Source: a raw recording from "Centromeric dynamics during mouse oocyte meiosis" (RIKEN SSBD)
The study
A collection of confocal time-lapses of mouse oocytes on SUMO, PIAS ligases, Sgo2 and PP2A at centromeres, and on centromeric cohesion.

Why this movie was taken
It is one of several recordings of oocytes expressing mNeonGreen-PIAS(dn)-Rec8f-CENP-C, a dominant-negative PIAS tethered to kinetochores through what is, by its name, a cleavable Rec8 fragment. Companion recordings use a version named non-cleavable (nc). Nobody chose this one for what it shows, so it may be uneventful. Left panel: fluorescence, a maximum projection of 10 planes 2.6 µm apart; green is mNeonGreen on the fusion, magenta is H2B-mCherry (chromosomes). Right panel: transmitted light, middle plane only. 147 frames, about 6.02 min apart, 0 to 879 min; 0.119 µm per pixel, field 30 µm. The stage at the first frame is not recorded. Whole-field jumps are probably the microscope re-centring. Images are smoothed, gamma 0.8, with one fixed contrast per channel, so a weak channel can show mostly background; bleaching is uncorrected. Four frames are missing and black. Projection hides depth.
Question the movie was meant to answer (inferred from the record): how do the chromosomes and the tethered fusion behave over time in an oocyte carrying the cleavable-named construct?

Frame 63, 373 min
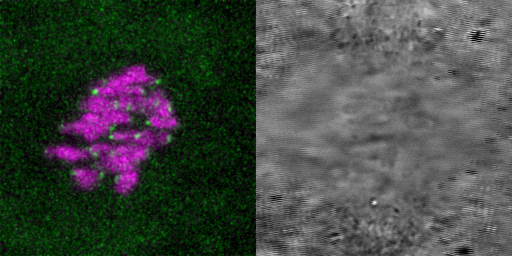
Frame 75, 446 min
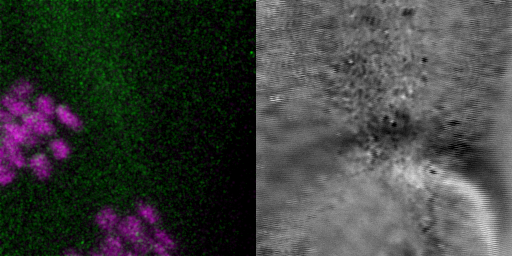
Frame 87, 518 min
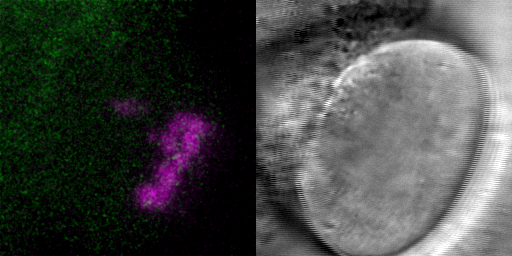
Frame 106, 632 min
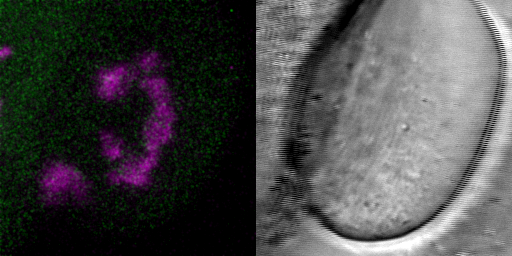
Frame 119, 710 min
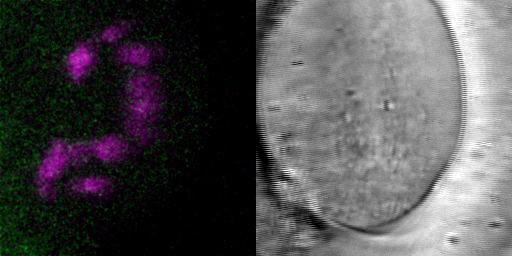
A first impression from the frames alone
Beaded chromatin thread trails toward the oocyte during polar body formation. Seen: one faint body at 518 min is replaced at 524 min by a thin row of about three weak H2B-mCherry beads, roughly 8 µm long, pointing from the polar body set toward the oocyte. By 548 min more compact bodies lie on that side. My notes called this only a possible laggard. Inference: it could be a stretched lagging dyad, separated sister chromatids, or a chromatin bridge caught near the closing furrow. Incomplete cleavage of arm cohesin or merotelic attachment could each cause it.

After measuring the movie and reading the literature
One-frame chromosome streak inside a new polar body
In one of 147 frames, about 84 minutes after a mouse egg divided, roughly half to one chromosome's worth of DNA appeared in the newly made polar body as a thin beaded streak pointing toward the egg, and six minutes later a compact chromosome-sized body lay near where its tip had been.

The deciding tests cannot be run: the copy has no single planes, no microtubule or membrane label, and kinetochore signal in the polar body is too dim. Two measurements went against a simple story of one chromosome stretching and returning. The signal is not constant (60, 100, 158 in frames 87-89), and the body does not travel back.

What is seen is one event in one oocyte, in one frame. After anaphase at frame 74, the polar body set forms a bent bar. At frame 88 three dim beads, about 9 µm in all and 1.2 µm wide, point from its side toward the oocyte. They are not noise: their signal is five times the highest of 5,882 empty boxes. Weak light joins the beads; none joins them to the bar. The row lies inside the polar body outline. Six minutes later there is one compact body near the place of the leading bead.

The row holds about half to one dyad, depending on the standard: 0.54-0.61 of half an isolated bivalent, about 1 of the whole set divided by forty. A single chromatid is as possible as a dyad. A maximum projection makes such sums rough. It could also have produced the beads, because planes 2.6 µm apart would break an oblique thin body into dots. It could line up separate chromosomes too: L15 frame 102 has a similar row of separate pieces. Motion of the whole field is disfavoured because the bar is not widened.

My preferred reading, about 55%, is a single chromosome away from the bar on the oocyte-facing side, caught elongated and oblique. Measured from the distal edge, the body is at 7-8 µm in frames 86-87 and 19-21 µm in frames 88-92. The 11.6 µm step in six minutes leaves open that these are different bodies coming into the imaged depth. From frame 89 the main set breaks into smaller pieces, and other chromatin comes within 3.7 µm of the body.

A bridge or anaphase laggard is less likely, since no H2B is seen in the visible midzone in frames 76-84, although the polar body set was then partly out of view.

Only one other movie can test recurrence, and it lacks the thread: 0 of 1. No link to the construct follows. The nearest paper opened, PMC10654508, makes midzone microtubules plausible at this time but shows no such chromosome in the passages read. Ding et al. 2018 could not be read. A single frame with no test of cause deserves a low score.

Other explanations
1. Bodies entering the imaged depth, so that frames 86, 87, 88 and 89 are not one object (about 15%). For: rising signal and the 11.6 µm step. Against: bodies on the same side in successive frames.
2. Several unrelated chromosomes lined up in projection (about 10%). For: L15 frame 102 shows three nearly collinear pieces of 58, 51 and 105 units in a movie whose set/40 is 98, so such rows do occur. Against: here the beads sum to about half to one dyad, are thin, and are followed by one body.
3. Separated sister chromatids or a single chromatid as the true identity: overlaps the main reading, not separable; about half a dyad by one standard. Two chromatids in line as the cause of the beads, about 5%.
4. Lagging chromosome from anaphase (about 7%). Against: nothing in the visible midzone in frames 76-84. For: the polar body set was partly or wholly out of view then.
5. Chromatin bridge between the two sets (about 4%). Against: no link to the bar and no H2B in the visible midzone. Histone-poor bridges untested.
6. Motion of the whole field during the stack (about 4%). Against: bar row widths 18-54 px in frame 88, 12-55 px in frame 89. Motion of that one body alone is not excluded.

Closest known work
NEAREST OPENED: PMC10654508 (passages), on the mouse oocyte midbody. Same: telophase I in mouse oocytes, with midzone microtubules and late telophase about 2 h 20 min after anaphase onset, so microtubules at 84 min are plausible. Differs: no chromosome stretched or travelling along them in the passages read. Left as new: only this one unexplained frame.
PMC12436617 (opened, passages): cites Ding et al. for PIAS/SUMO maintaining pericentromeric cohesion after anaphase I; nothing on polar body threads in the passages.
PMC8629431 (opened, passages): Rec8 cleavage and cohesin protection in live mouse oocytes; nothing on threads in the passages.
PMC3220673 (opened, passages): spindle checkpoint in mouse oocytes; not relevant to threads.
PMC6680117 (abstract only): merotelic and lagging chromosomes in mouse meiosis II.
PMC2562520 (abstract only): anaphase I bridges in fly male condensin II mutants.

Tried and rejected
Noise: rejected.
Whole-field motion: disfavoured.
My own claim that the body returned to the set: withdrawn after measuring against the polar body edge. That edge comes from dim projected green in a rotating cell, so it is rough.
Automated search for three faint collinear pieces from frame 50 on in six movies: finds only main frame 88, but it was tuned on that case and missed the visible row in L15 frame 102, so its negatives count for little.
Registration of the transmitted panel: script failed, not rerun.
Threshold check: the rise from frame 87 to 89 persists at a higher cut-off, 28, 58, 141.

